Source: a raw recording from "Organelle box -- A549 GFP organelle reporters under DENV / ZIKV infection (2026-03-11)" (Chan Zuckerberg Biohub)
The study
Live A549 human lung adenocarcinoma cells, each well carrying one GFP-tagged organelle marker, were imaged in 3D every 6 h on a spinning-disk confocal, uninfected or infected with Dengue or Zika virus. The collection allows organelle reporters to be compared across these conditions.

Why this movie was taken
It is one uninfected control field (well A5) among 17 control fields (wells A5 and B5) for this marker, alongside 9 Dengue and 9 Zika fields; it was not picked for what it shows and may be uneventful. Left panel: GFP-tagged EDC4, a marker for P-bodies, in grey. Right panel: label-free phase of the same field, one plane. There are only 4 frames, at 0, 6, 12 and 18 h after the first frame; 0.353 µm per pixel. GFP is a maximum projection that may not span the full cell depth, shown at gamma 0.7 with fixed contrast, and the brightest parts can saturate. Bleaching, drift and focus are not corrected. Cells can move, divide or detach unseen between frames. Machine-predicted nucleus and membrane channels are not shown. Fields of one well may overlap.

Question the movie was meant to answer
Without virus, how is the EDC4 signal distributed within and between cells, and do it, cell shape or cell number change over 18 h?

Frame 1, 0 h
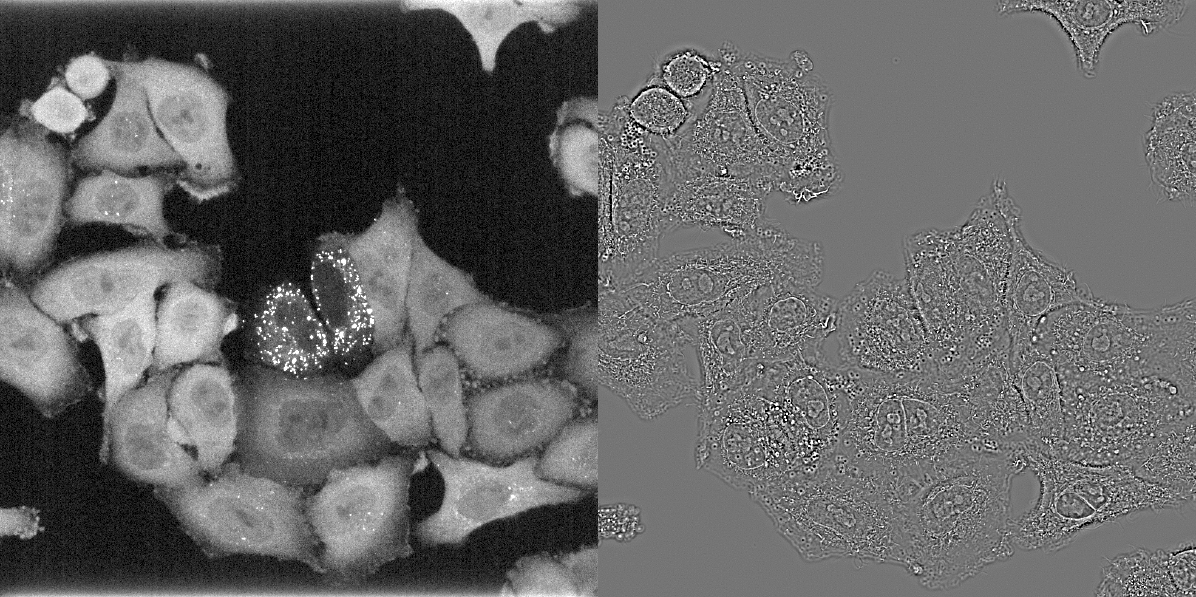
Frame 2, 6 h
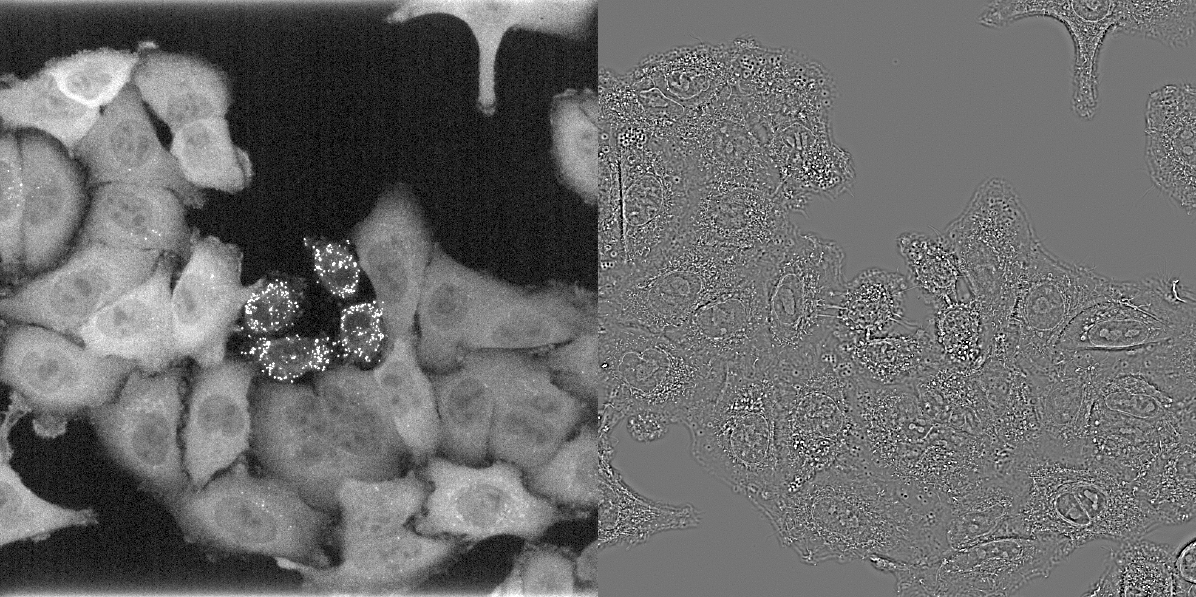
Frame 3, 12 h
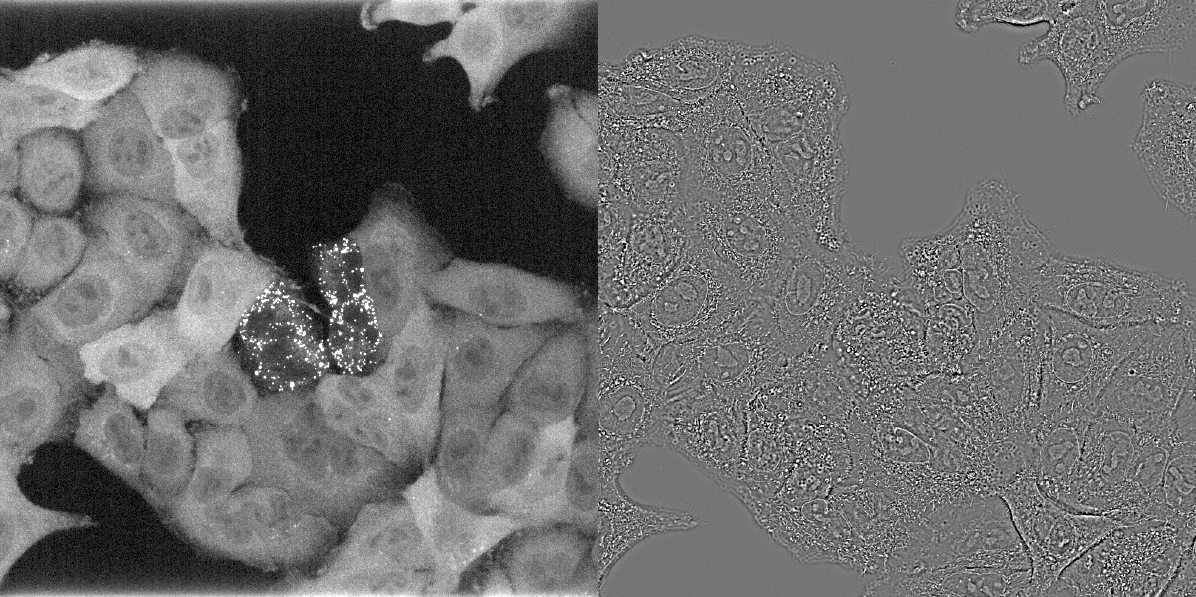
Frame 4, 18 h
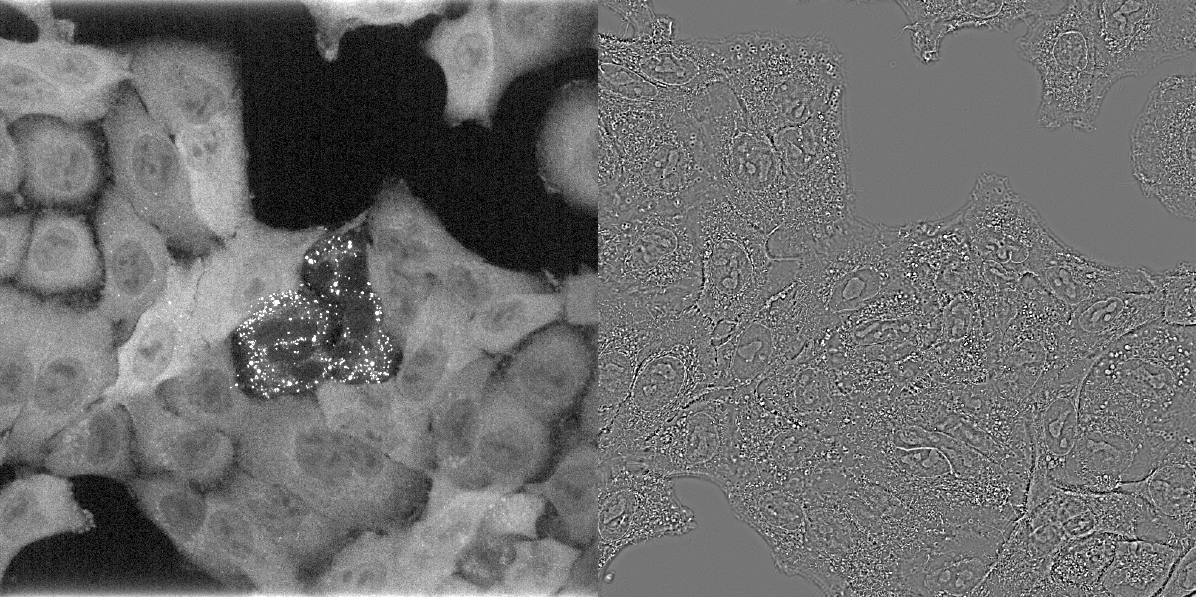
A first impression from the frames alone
Diffuse cells hold brighter dispersed EDC4-GFP than the cytosol of the punctate cells, yet hardly condense it. In all four frames the cytosol between puncta in the punctate cells is clearly dimmer than the smooth cytoplasm of most neighbours. If both cell types carried the same condensation-competent fusion with the same threshold, material above the dilute level of the punctate cells should also condense in the diffuse cells, which instead show at most a few small puncta. The contrast therefore argues against a simple difference in expression level. It suggests a qualitative difference: a truncated or cleaved tag, a fusion shielded from P-bodies, less client mRNA, or a regulated change in condensation threshold. If the punctate cells are the faithful reporters, measurements pooled over this line would mostly read non-P-body GFP, which matters for the virus comparison.

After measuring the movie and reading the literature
P-body label: few dotted cells, many smooth
In this cell line meant to light up P-bodies, one small group of cells gathers the green label into bright dots and leaves its cytoplasm dim, while the smooth cells around it hold roughly two to three times more spread-out label with almost no dots, for a reason these images cannot settle.

What cannot be tested here comes first: which molecule carries the GFP. There is no blot, sequence, co-stain, mobility measurement or single optical section, and my one in-image test of the nuclear clue was neutral.

EDC4 is a scaffold of P-bodies, so a faithful EDC4-GFP line should show cytoplasmic dots and a weak cytosol. In this field only one group of touching cells does (about 8% of cell area); the neighbours glow smoothly with almost no dots.

That contrast is real. With the display gamma undone and background removed, cytosol between dots reads 10-13 units against 32-35 in nearby diffuse cells, 2.6-3.2-fold, in 4 of 4 frames. It recurs in 4 of 5 other movies, 16 of 16 frames, at 1.8-3.4-fold; the fifth has no punctate cell. Control, Dengue and Zika wells all show it, so virus is not needed.

Could the projection have made it? A maximum projection records the brightest plane, not summed thickness, but it can add haze and noise. Four rounded punctate cells read 12-17, four rounded diffuse cells 30-67, with no overlap, so flatness is not the cause. Glare from dots shrinks the gap. Real dots pasted on diffuse cytoplasm are recovered. Saturation of the dots prevents comparing total GFP.

The first reader's step from this to "not simply expression" is reasonable but assumes one fixed saturation level, which multicomponent condensates need not have. I looked for a stronger clue in the nucleus. Signal over diffuse nuclei is high (33.5 vs 8.9), and full-length EDC4 is reported absent from nuclei unless given an NLS (PMC9987799). But the nucleus/cytoplasm ratio does not separate the groups (0.90 vs 0.67, p=0.16), and a nucleolar-dip test was neutral. Haze over the nucleus is not excluded, so this stays a visual hint.

The punctate pattern lasts 18 h, and in one group two cell bodies become four. Inheritance is inferred; the divisions were not seen.

I favour a mixed reporter population, the minority carrying the competent fusion (about 0.45). Rivals are diffuse cells without P-bodies (0.2; LSm14a depletion disperses GFP-EDC4, PMC9987799), a mix-up with another GFP line such as LC3 (0.15; PMC2843706), and overexpression or aggregation in the punctate cells (0.15). In DENV_6 a few granular patches had a dimmer haze, which would favour a continuum.

No paper accompanies the data and the record does not describe the construct. The nearest opened paper is PMC9987799; what remains new is only the unprovoked coexistence in this line. Mixed reporter lines are ordinary. The practical warning stands: field averages here mostly read GFP outside dots.

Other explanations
(1) Same intact fusion, diffuse cells lack or dissolve P-bodies (low LSM14A/DDX6, fewer client mRNAs, regulated threshold), about 0.2. For: GFP-EDC4 disperses through the cytoplasm after LSm14a depletion (PMC9987799); possible intermediate cells. Against: most unstressed A549 cells would have to lack P-bodies; no switch noticed in 18 h, though only 4 frames. (2) Mix-up or cross-contamination with another GFP line of the box, about 0.15. For: LC3, LAMP1, PNPLA2 and GOLGA2 lines were imaged alongside; EGFP-LC3 is diffuse in cytoplasm and nucleus with puncta (PMC2843706). Against: no direct evidence; puncta show no consistent phase signature of droplets or lysosomes (z -1.5 to 2.6; weak, one plane). (3) Punctate cells overexpress or aggregate the fusion, majority is the weak normal reporter, about 0.15. For: numerous saturated puncta. Against: weak normal EDC4 should still mark P-bodies; the dilute level is lower, not higher. (4) Optics, display or autofluorescence, about 0.05. Against: rounded-cell control, glare direction, pasted puncta detected, interpuncta cytosol 10-13 vs about 1-6 in a near-negative cell. One fixed saturation level plus different expression is disfavoured, but multicomponent condensates need not have one fixed level.

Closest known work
Nearest: PMC9987799 (opened): HEp-2 cells; GFP-EDC4 becomes diffuse in the cytoplasm when LSm14a is depleted; EDC4 not detected in the nucleus without an added NLS. Same: dispersed EDC4 fusion without P-bodies. Differs: knockdown and transient transfection. What is left as new: only that the two patterns coexist unprovoked in this A549 line, with the dispersed level measured. PMC2843706 (opened): EGFP-LC3 diffuse in cytoplasm and nucleus with occasional puncta; similar look, different protein. PMC11098740 (opened): GFP-tagged clone collection in HEK293T and HAP1, localisation confirmed in the majority of clones; no EDC4 or A549 match. PMC13586276 (not opened, abstract only): N4BP1 colocalises with EDC4 in P-bodies.

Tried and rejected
Nuclear signal as proof of free GFP: nucleus/cytoplasm ratio 0.90 vs 0.67, p=0.16, and nucleolar dip 0.27 vs 0.29, p=0.25; both failed to support it, so the claim was reduced to a visual hint. Phase signature of puncta: inconclusive (z -1.5 to 2.6). Granularity vs dispersed level in patches outside the punctate groups: 0-7 granular patches per frame, mixed direction (lower in DENV_6, higher in main), too few. First rounded-cell comparison used misplaced spots; redone correctly in a check. Two odd N/C values (2.12, 1.29) probably reflect thin edges. Some nucleus spots share a cell, so spots are not independent cells. Thresholded regions caught a bright strip at the lower edge, excluded in checks. Nuclei in the late punctate group were not counted; cells overlap.

